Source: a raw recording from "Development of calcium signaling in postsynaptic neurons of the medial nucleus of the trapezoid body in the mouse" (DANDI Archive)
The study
The MNTB is an auditory brainstem relay of glycinergic neurons, each driven by a giant glutamatergic synapse, the calyx of Held. The authors image calcium in brainstem slices from mice aged one day to three weeks, spanning hearing onset (about day 12), while giving receptor agonists or trains of electrical stimuli, to ask how calcium signalling through these receptors changes with age.

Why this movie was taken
It is one recording of many, not chosen for what it shows. The slice is from a postnatal day 7 mouse, sex unknown; NMDA is applied in a run that also tests the NMDA receptor blocker AP5. Times, order and doses are not stored. Widefield GCaMP fluorescence, brighter when calcium rises. Left: fluorescence, uncorrected for bleaching. Right: dF/F against the first 40 s, smoothed and roughly corrected for bleaching; dark grey is no change, black -14.4%, white +43.2%. Motion is uncorrected: paired light and dark edges suggest movement, slow darkening may be bleaching, and bands or uniform shifts may be optical. 200 frames, one in three raw frames (about 9 s apart), 0 to 29.9 min; pixels binned 3x3. Scale not recorded; view may be rotated or mirrored.

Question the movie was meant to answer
Does calcium in these cells change during the run, when and in which cells, and can any change be told apart from movement, bleaching or optical shifts?

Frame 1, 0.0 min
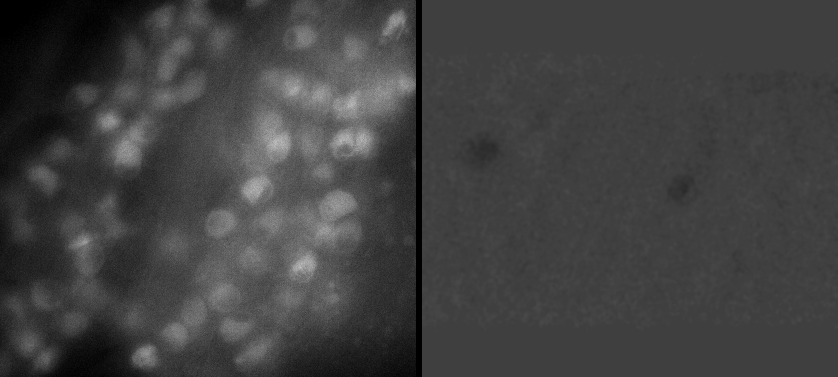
These are principal neurons of the medial nucleus of the trapezoid body at postnatal day 7, about five days before hearing onset. Rounded somata lie in clusters around a cell-poor zone that is probably crossed by axon bundles. In vivo, each neuron is driven by a calyx of Held releasing glutamate and relays timing as glycinergic inhibition. Known from other work, AMPA receptors carry the fast current, while NMDA receptors, abundant before hearing and later reduced, admit calcium once depolarization relieves their magnesium block. Bath NMDA should therefore load these neurons with calcium directly and, through depolarization, via voltage-gated channels. AP5 competes for the glutamate site and should prevent this if the receptors are responsible.

The population now looks to be at rest, with most of the dF/F map flat. Resting GCaMP fluorescence differs among somata, reflecting expression, focal depth or resting calcium, so brightness alone does not mark activity. Several cells have a darker interior, as expected when the indicator is excluded from the nucleus, a sign often taken as healthy. Two separate somata sit below their own 40 s average, so they were brighter later in the baseline. Because neighbours stay flat and neither shows paired edges, small spontaneous calcium rises are more likely than movement.

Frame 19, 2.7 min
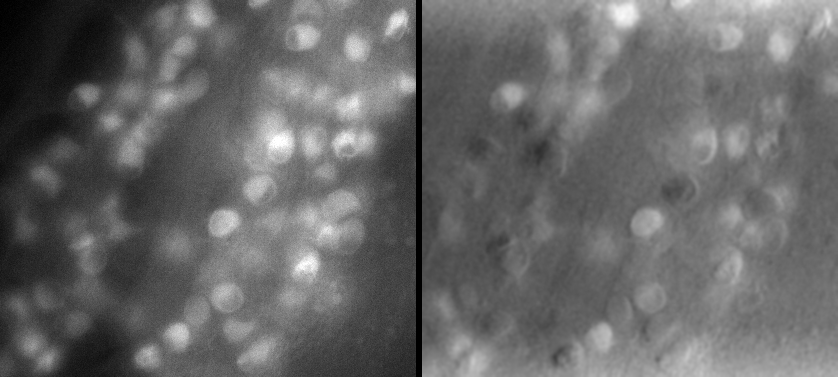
The neurons leave rest in two phases: scattered somata gain calcium one at a time, then nearly all are recruited together. One neuron beside the cell-poor zone climbs by about 14% by 0.8 min and stays there, a blurred, probably deeper soma brightens by 0.9 min, and the round neuron bordering the zone creeps up from about 1.7 min. Between 2.4 and 2.7 min somata on both sides of the zone rise within about half a minute. In three other NMDA recordings of this dataset the shared rise also starts near 2.5 to 2.7 min, so drug arrival probably triggers it. The earliest cells, nearly two minutes ahead, may instead have been spontaneously active.

Whole-soma brightening without a dark partner, as in the round neuron, supports calcium entry. The tissue has drifted by less than a tenth of a soma diameter, enough to give the paired rims, so crescents and darkened somata remain ambiguous. The diffuse rise at 2.7 min, about 8% even in the cell-poor zone, lies in the middle of the field, where the edge bands do not reach. Neuropil and out-of-focus neurons responding with the somata explain it better than an optical shift.

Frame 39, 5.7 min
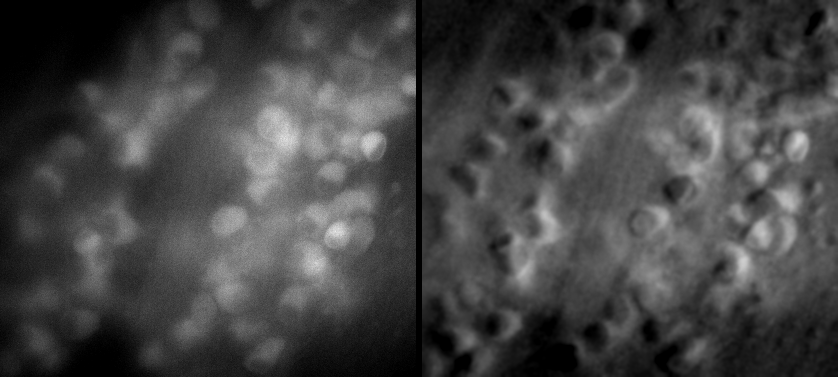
The shared calcium rise peaks and then recedes. At 3.0 min somata on both sides of the cell-poor zone and the haze around them reach their maximum together, typically 10 to 30% above the level a minute earlier, which supports a population response to NMDA. Half of the central rise is gone by about 4.5 min and a third remains at 5.7. The round neuron bordering the zone follows the same course: followed as it drifts, it peaks near 35% above rest and is still about 16% up at the end. The earlier neuron beside the zone falls from about 30% to under 10%, so cells differ mainly in how much signal they keep. Receptor desensitization, calcium extrusion, washout or AP5 could each explain the fall.

Two neurons in the cluster beyond the zone look bright late. Followed as the tissue moves, both rose with the population and decline only slightly, so they suggest slow clearance or continued entry, not a renewed rise; they also stand out because the haze fades. From 2.9 to 4.3 min the tissue slides by about a sixth of a soma diameter, giving bright crescents beside dark ones, perhaps with swelling from ion and water entry. The edge darkening at 5.7 min comes and goes in single frames and spares the middle, so those cells need not have lost calcium.

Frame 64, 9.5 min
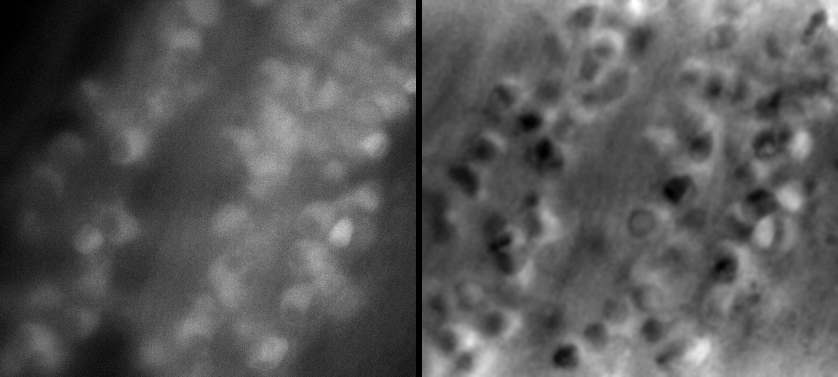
The population continues to wind down, and no new wave of calcium entry appears. Central fluorescence falls from about a third of its peak rise to about a tenth. The round neuron bordering the cell-poor zone, followed as it drifts, drops from about 16% to roughly 8% above rest by 8.9 min, and a small soma in the cluster beyond fades into the haze. This slow decline fits pumps and exchangers clearing calcium as NMDA receptor drive weakens, but the cells are also blurring, so lost focus and bleaching account for part of it. Washout, AP5 and desensitization remain indistinguishable without application times.

One neuron in that cluster stays the brightest, perhaps through continued entry or poor clearance, yet it too dims steadily by several percent. Several sites in the difference map, including one next to the zone, darken further. They mark where bright cells sat during the baseline; those cells have drifted and lost sharpness, so this need not be calcium falling below rest.

The tissue margins flip between bright and dark many times, often in one frame, with cells and background changing together and the middle unaffected. Exposure or illumination timing is a likelier cause than any neuronal response.

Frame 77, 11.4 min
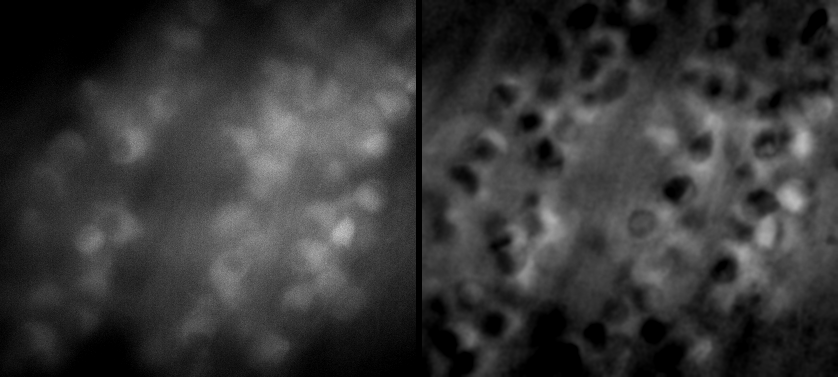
The neurons show no new calcium response; their fluorescence sinks slowly. From 9.5 to 11.4 min central signal drops by less than 2%, the persistently bright neuron in the cluster beyond the cell-poor zone dims gradually, and no second wave of recruitment appears. Late calcium clearance, bleaching and progressive blurring could all contribute, and this stretch cannot separate them.

The difference map looks nearly fixed, but that does not show steady cells. Its dark somata and the faint dark rim of the round neuron are largely the negative of the baseline layout, while in the fluorescence itself the round neuron is melting into the haze and neighbouring outlines are softening. The tissue still creeps by a few hundredths of a soma diameter and slips further out of its original focal plane, so the dark sites say little about calcium in the cells now lying there.

Neurons and background at two opposite margins are dark in most frames from 10.9 min and dark throughout 11.1 to 11.4, as they had been in isolated frames before, while the centre hardly changes. This is not evidence of AP5 action or calcium loss in those cells.

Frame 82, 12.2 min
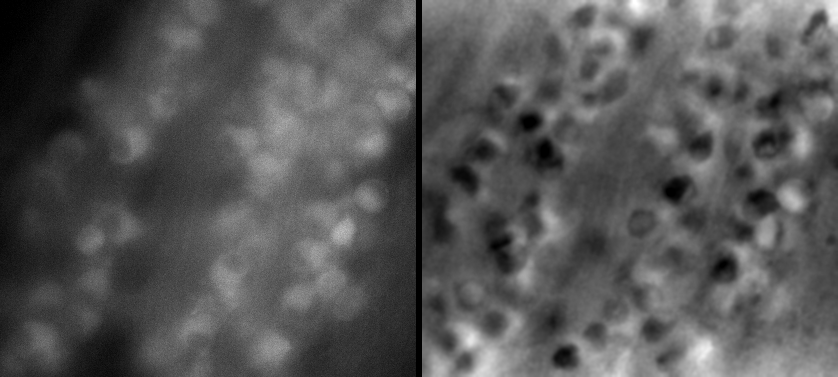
The neurons show no convincing calcium change here. Over these 50 seconds the central cells keep almost the same appearance, and the bright neuron in the cluster beyond the cell-poor zone remains the brightest there. Its slow fall since the shared response still fits continued entry or sluggish clearance, with blurring contributing.

The round neuron bordering the zone can no longer be told from the surrounding haze in the fluorescence; the outline left in the difference map is mostly its baseline position. The same holds for the strongly dark central somata, which sit where bright cells were at the start, so their calcium cannot be read.

At 12.2 min, somata and the tissue between them brighten together at two opposite margins within one 9 s step, while the centre stays within about 0.1%. NMDA-driven entry should stand out in somata and differ between cells. This change depends only on distance from the margin, so uneven exposure or illumination timing is the likely cause, and the apparent deficit of many marginal cells was partly optical.

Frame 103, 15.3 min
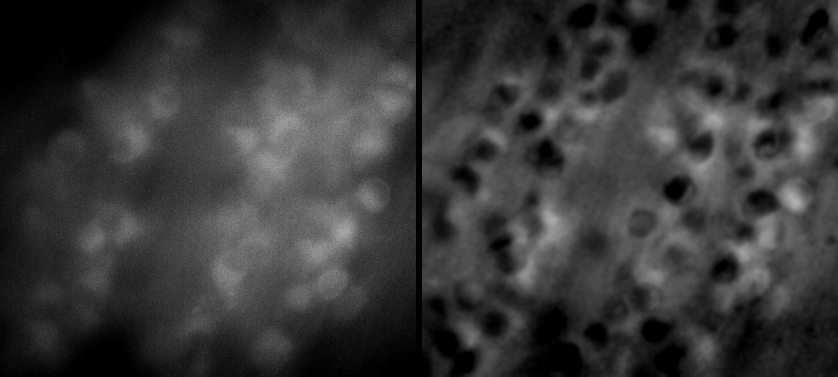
The neurons show no new population calcium wave; cells continue to fade and pass in and out of focus. In the cluster beyond the cell-poor zone, the most persistently bright soma loses about 5% between 12.2 and 15.3 min. This is the slow slide it has followed since the shared response, not a separate recovery. Late clearance is plausible, but cell edges across the centre lose nearly a fifth of their sharpness over the same minutes, so blurring and bleaching may be enough.

Its bright neighbour is a soma whose thin outline has only recently become crisp. A second soma nearby stands out as a clear disc by 14.3 to 14.7 min, yet its own fluorescence does not rise; its outline sharpens while the tissue around it dims. Cells are therefore entering the focal plane as others leave it, and their brightness on the difference map reflects what lay there during the baseline, not calcium entry.

Cells and background at two opposite margins jump between bright and dark repeatedly, often within 9 s, and the centre does not follow. This argues against AP5 or calcium loss there.

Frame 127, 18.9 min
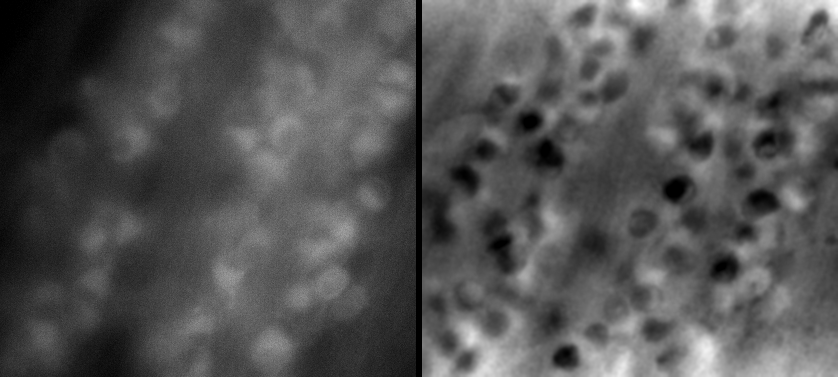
The neurons show no new calcium rise confined to somata, and no second wave of NMDA-type recruitment. Cells in focus in the cluster beyond the cell-poor zone keep fading: the soma beside a strongly dark site loses about 2% and the long-bright soma about 4% between 15.6 and 18.9 min. The disc-like soma nearby holds steady to slightly lower. Clearance could contribute, but bleaching and slight blurring would look the same.

From about 18.4 min, part of that cluster and the cell-poor tissue along its outer edge brighten by about 1 to 2%. Somata do not rise above their surroundings, so this could be a weak neuropil signal, a change in light or the start of a focus shift; it is not a soma-specific response.

The round neuron's outline and the strongly dark sites persist on the difference map mainly as traces of the baseline layout. Cells and background at two opposite margins alternate between bright and dark through the interval, including dark spells at 16.5, 17.4 to 17.6 and 18.0 to 18.1 min. Calcium stores and pumps would not reset so many cells together within 9 s.

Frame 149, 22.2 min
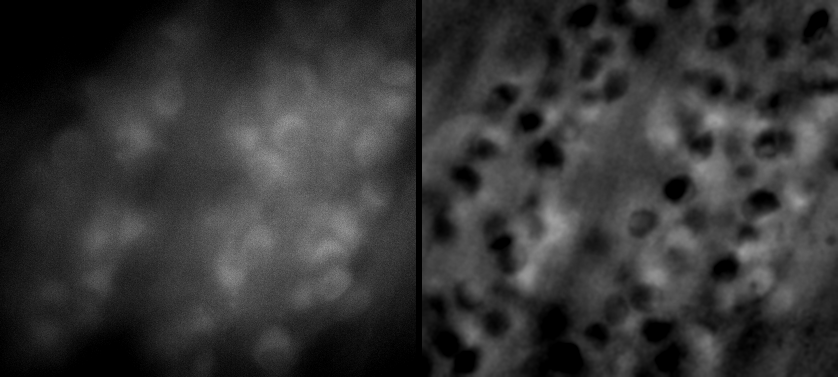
The neurons show no calcium response, but they do not hold steady: the tissue moves again and the cells still in focus keep fading. Between 18.9 and 22.2 min the slice slides by roughly a tenth of a soma diameter and its cells blur further. The long-bright soma and its outlined neighbour in the cluster beyond the cell-poor zone each lose about 7%. Movement, blur and bleaching can account for this, so calcium clearance cannot be claimed.

The weak brightening on one side of that cluster levels off by about 20 min and then recedes. It involves somata and cell-poor tissue alike, and the renewed displacement makes a focus change at least as likely as diffuse calcium entry. The round neuron and the strongly dark sites remain on the difference map as traces of the baseline layout.

Cells and background at two opposite margins are dark at 19.1 to 19.3, 19.6, 19.9, 20.7 and 22.1 to 22.2 min and bright in most frames between. This does not show AP5 lowering calcium. Without an ongoing NMDA response to suppress, this stretch cannot show whether AP5 is present or working.

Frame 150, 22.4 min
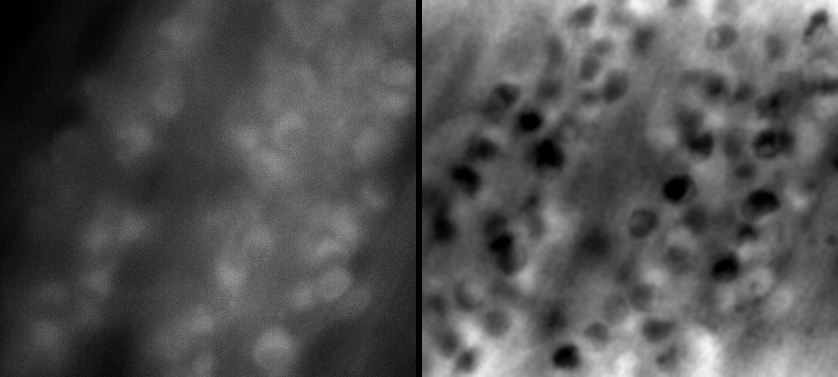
The neurons show no calcium change in this single 9 s step. Somata, neuropil and cell-poor tissue at two opposite margins brighten together, while the centre stays the same. NMDA-driven entry should raise somata above their surroundings and differ between cells; here the gain depends only on distance from the margin, as changing exposure or illumination would produce. The margins now rise well above baseline, which could pass for a response, but their baseline mixed bright and dark states, so the bright state alone reads as a gain.

In the centre, the outlines of the round neuron and the strongly dark sites are inherited from the baseline image. Their persistence shows neither still tissue nor steady calcium. In the fluorescence, the cells now in view keep their places across this step, as expected over so short a time, and nothing reveals renewed NMDA receptor activation or AP5 block.

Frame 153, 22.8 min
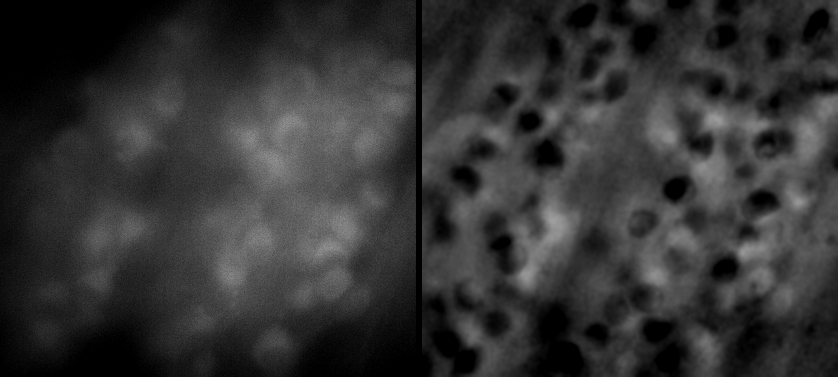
The neurons show no calcium change of their own. Between 22.4 and 22.7 min, somata, neuropil and cell-poor tissue at two opposite margins darken together, then stay low at 22.8. The size of the loss depends on how close a cell lies to the margin rather than on which cell it is: somata in the same cluster go from slightly low to strongly dark near the margin, while those nearer the centre barely change. Calcium clearance or AP5 block should instead follow each neuron's own calcium load.

The dark central sites, including the round neuron's outline, carry the negative of the baseline image, so their constancy does not show that calcium is steady. In the fluorescence, the disc-like soma keeps its place and brightness over these few frames.

These shifts leave the middle of the field unchanged, so they cannot explain the broad central rise at 2.7 to 3.2 min. That rise keeps its weight as evidence of an NMDA response in somata and the haze around them.

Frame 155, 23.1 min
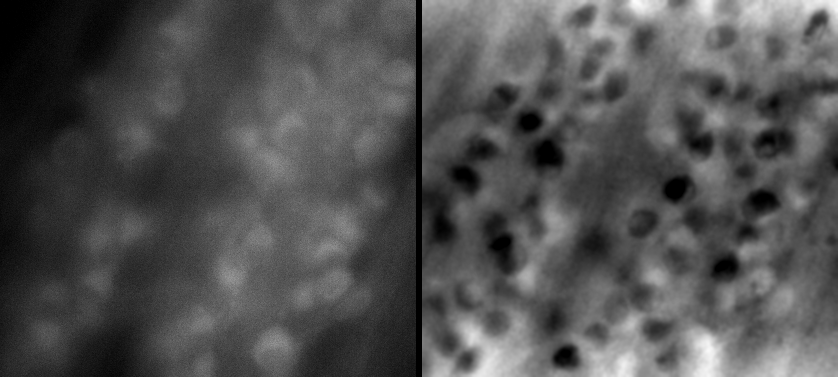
The neurons show no calcium change over this half minute. The cells still in focus keep their outlines, and central fluorescence stays within about 0.2%. The only event comes between 23.0 and 23.1 min, when somata, neuropil and cell-poor tissue at two opposite margins brighten together and return to much the same state as at 22.4 min. NMDA-driven entry, filling each neuron to its own level, would be unlikely to reproduce that state so fast.

Most marginal somata lose much of their apparent deficit in the bright state, so part of it was optical. One site at the margin stays strongly dark as its neighbours lighten. Like the dark central sites, it probably marks where a bright cell lay during the baseline, since cells have moved and blurred since then; it need not be a neuron low in calcium. There is no sign of renewed NMDA receptor activation or AP5 block, and the difference map cannot show whether resting calcium is steady.

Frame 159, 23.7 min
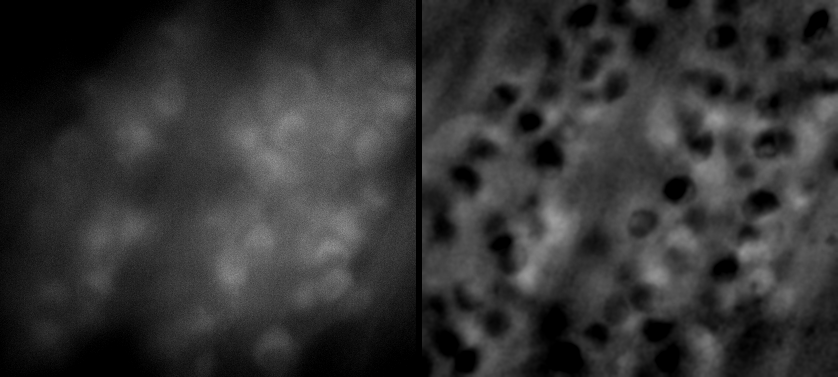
The neurons show no calcium change that stands apart from slow fading. Nothing changes until 23.3 min. Then, within about 9 s, somata, neuropil and cell-poor tissue at two opposite margins darken together and drift slightly lower by 23.7. Clearance by pumps and exchangers, or AP5 blocking NMDA receptors, should lower signal mainly in calcium-loaded somata, not in cell-poor tissue too.

Sites at the margins now fall to the floor of the dF/F scale, but most were already lower than the tissue around them when the margins were bright. The shift therefore adds a shared dimming to older, site-specific offsets left by cells that have moved or blurred since the baseline. Any small calcium change there would be hidden.

The centre dims by under 1% over the same frames, in somata and cell-poor tissue alike. Bleaching or further loss of focus fits that better than a neuronal response, and the unchanging dark outlines cannot exclude slow tissue movement, because they belong to the baseline layout.

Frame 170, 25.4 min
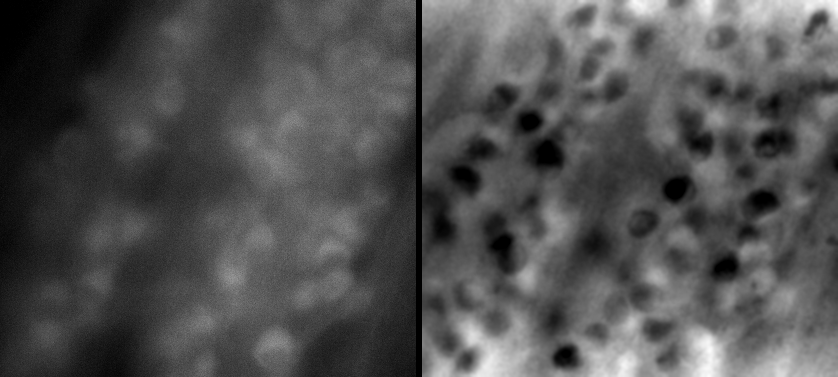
The neurons show no soma-specific calcium change. Central fluorescence stays within about 1% from 23.7 to 25.4 min, the soft-edged cells in view hardly move, and those in the cluster beyond the cell-poor zone fade only gradually. The tissue is nearly still over these two minutes, but most of the neurons that responded early are no longer sharply resolved, so a small change in their calcium could be missed.

Somata, neuropil and cell-poor tissue at two opposite margins are bright at 23.9 to 24.2 min, dark from 24.3 to 24.8, bright for one frame at 24.9, dark again, and bright at 25.4. The last step leaves the middle unchanged. NMDA-driven entry should not lift cell-poor tissue along with the cells, nor reverse within 9 s, so the large fractional rise at the margins is not a second response.

The dark outlines between the margins still mirror the baseline layout and say little about present calcium. With no ongoing calcium rise to suppress, AP5 action still cannot be judged.

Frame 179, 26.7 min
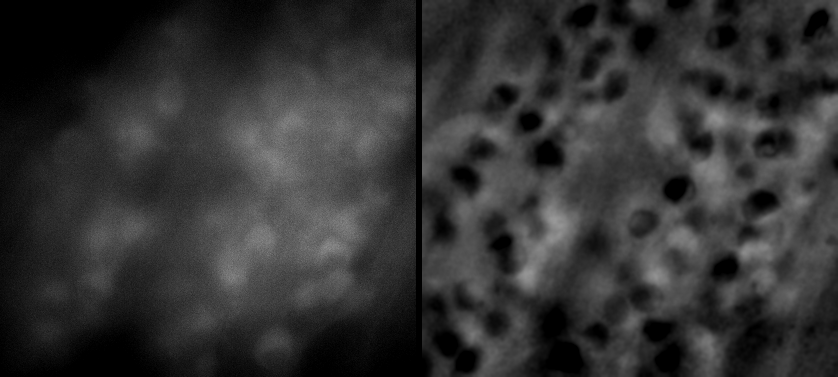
The neurons show no calcium change that lasts. The cells still visible in the centre keep their positions over this 1.3 min and continue the slow shared fading, which bleaching and blurring can explain.

Somata, neuropil and cell-poor tissue at two opposite margins stay bright to 25.6 min, darken by 25.8, pass through intermediate levels at 25.9 to 26.1, return to their former state by 26.2 to 26.4, and are dark again at 26.6 to 26.7. Two losses and a full recovery within about a minute, shared by tissue with few cells, do not fit NMDA receptors being blocked by AP5 and then reactivated. Because the change is even along each margin and absent in the middle, variable exposure or illumination timing is a better explanation than anything moving over the slice.

The round neuron's faint rim and the strongly dark sites remain on the difference map because the baseline they are compared with is fixed. They do not report the calcium of the cells now in those places. The marginal brightness at 25.4 min was therefore not a lasting second response.

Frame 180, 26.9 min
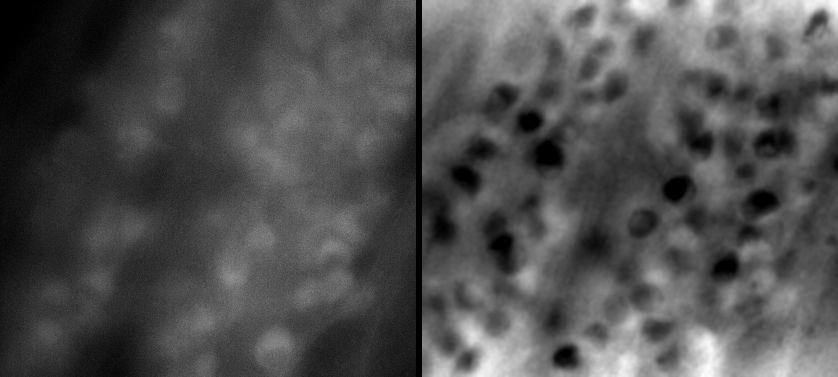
The neurons show no calcium change in this single step. Somata, neuropil and cell-poor tissue at two opposite margins brighten together, while the middle falls by about 0.6% in cells and background alike. NMDA-driven entry should raise somata above their surroundings, but the sites of marginal somata still sit below the tissue around them. In the raw fluorescence, marginal cells and fibre-like streaks become easier to see simply because more light is recorded there; the cells in the middle are no sharper than before.

The round neuron's outline looks slightly darker, but nearby tissue dims too, and that outline mainly records where the neuron lay during the baseline. Neither calcium clearance nor AP5 block can be inferred. The strongly dark sites are equally uninformative about tissue movement, so this frame adds only that no cell responds on its own.

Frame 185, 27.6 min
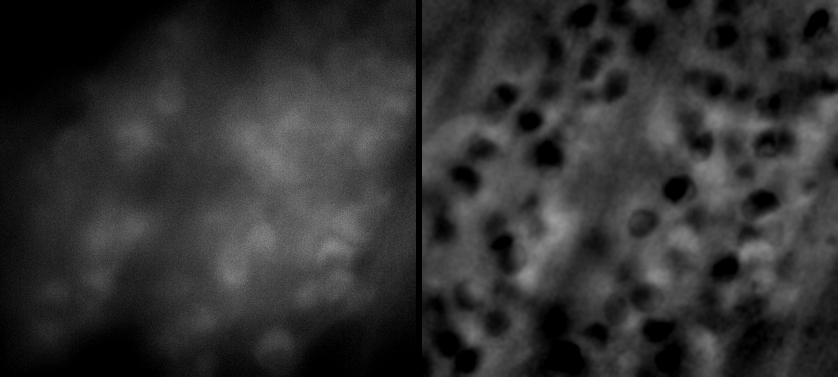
The neurons show no calcium change. Central fluorescence stays within about half a percent, and the blurred cells still in view keep their places over this 45 s.

Somata, neuropil and cell-poor tissue at two opposite margins dim partway at 27.0 min, recover at 27.2, darken strongly at 27.3, recover almost exactly at 27.5 and darken again at 27.6. Slice perfusion and AP5 binding would be unlikely to block and release NMDA receptors on alternate frames, and calcium pumps would not return so many cells to the same levels each time. The disturbance reverses within one 9 s step and spares the middle, so it probably arises from one exposure to the next in the imaging system rather than in the slice.

The round neuron's faint rim and the dark outlines persist on the difference map as marks of the baseline layout. The neurons behind the early response are now too blurred for small calcium changes to be judged.

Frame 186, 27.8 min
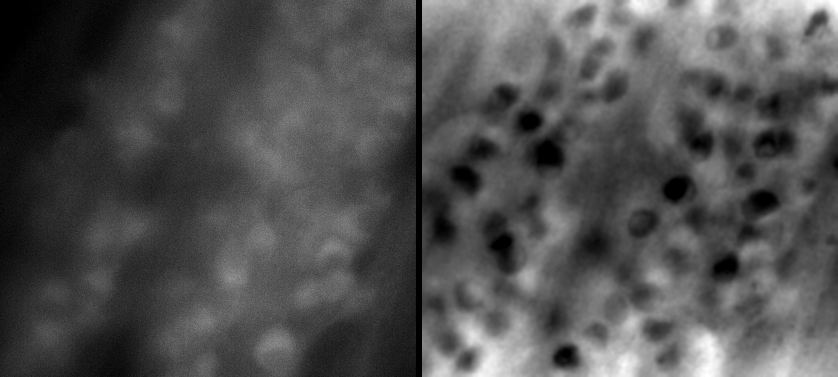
The neurons show no calcium change in this single step. Within about 9 s, somata, neuropil and cell-poor tissue at two opposite margins brighten strongly together, while the middle stays within about 0.2%. In the cluster beyond the cell-poor zone, the gain grows steadily toward the margin, so neighbouring neurons change according to position. NMDA-driven entry would instead follow each cell's receptors and membrane potential. The sites of marginal somata lighten but stay below the tissue around them, so they show no calcium rise of their own.

Nearer the middle, the round neuron's outline and the strongly dark sites barely change, as expected of marks left by the baseline layout. They cannot show that calcium is steady, and sites at the floor of the dF/F scale could hide small changes. AP5 action still cannot be judged.

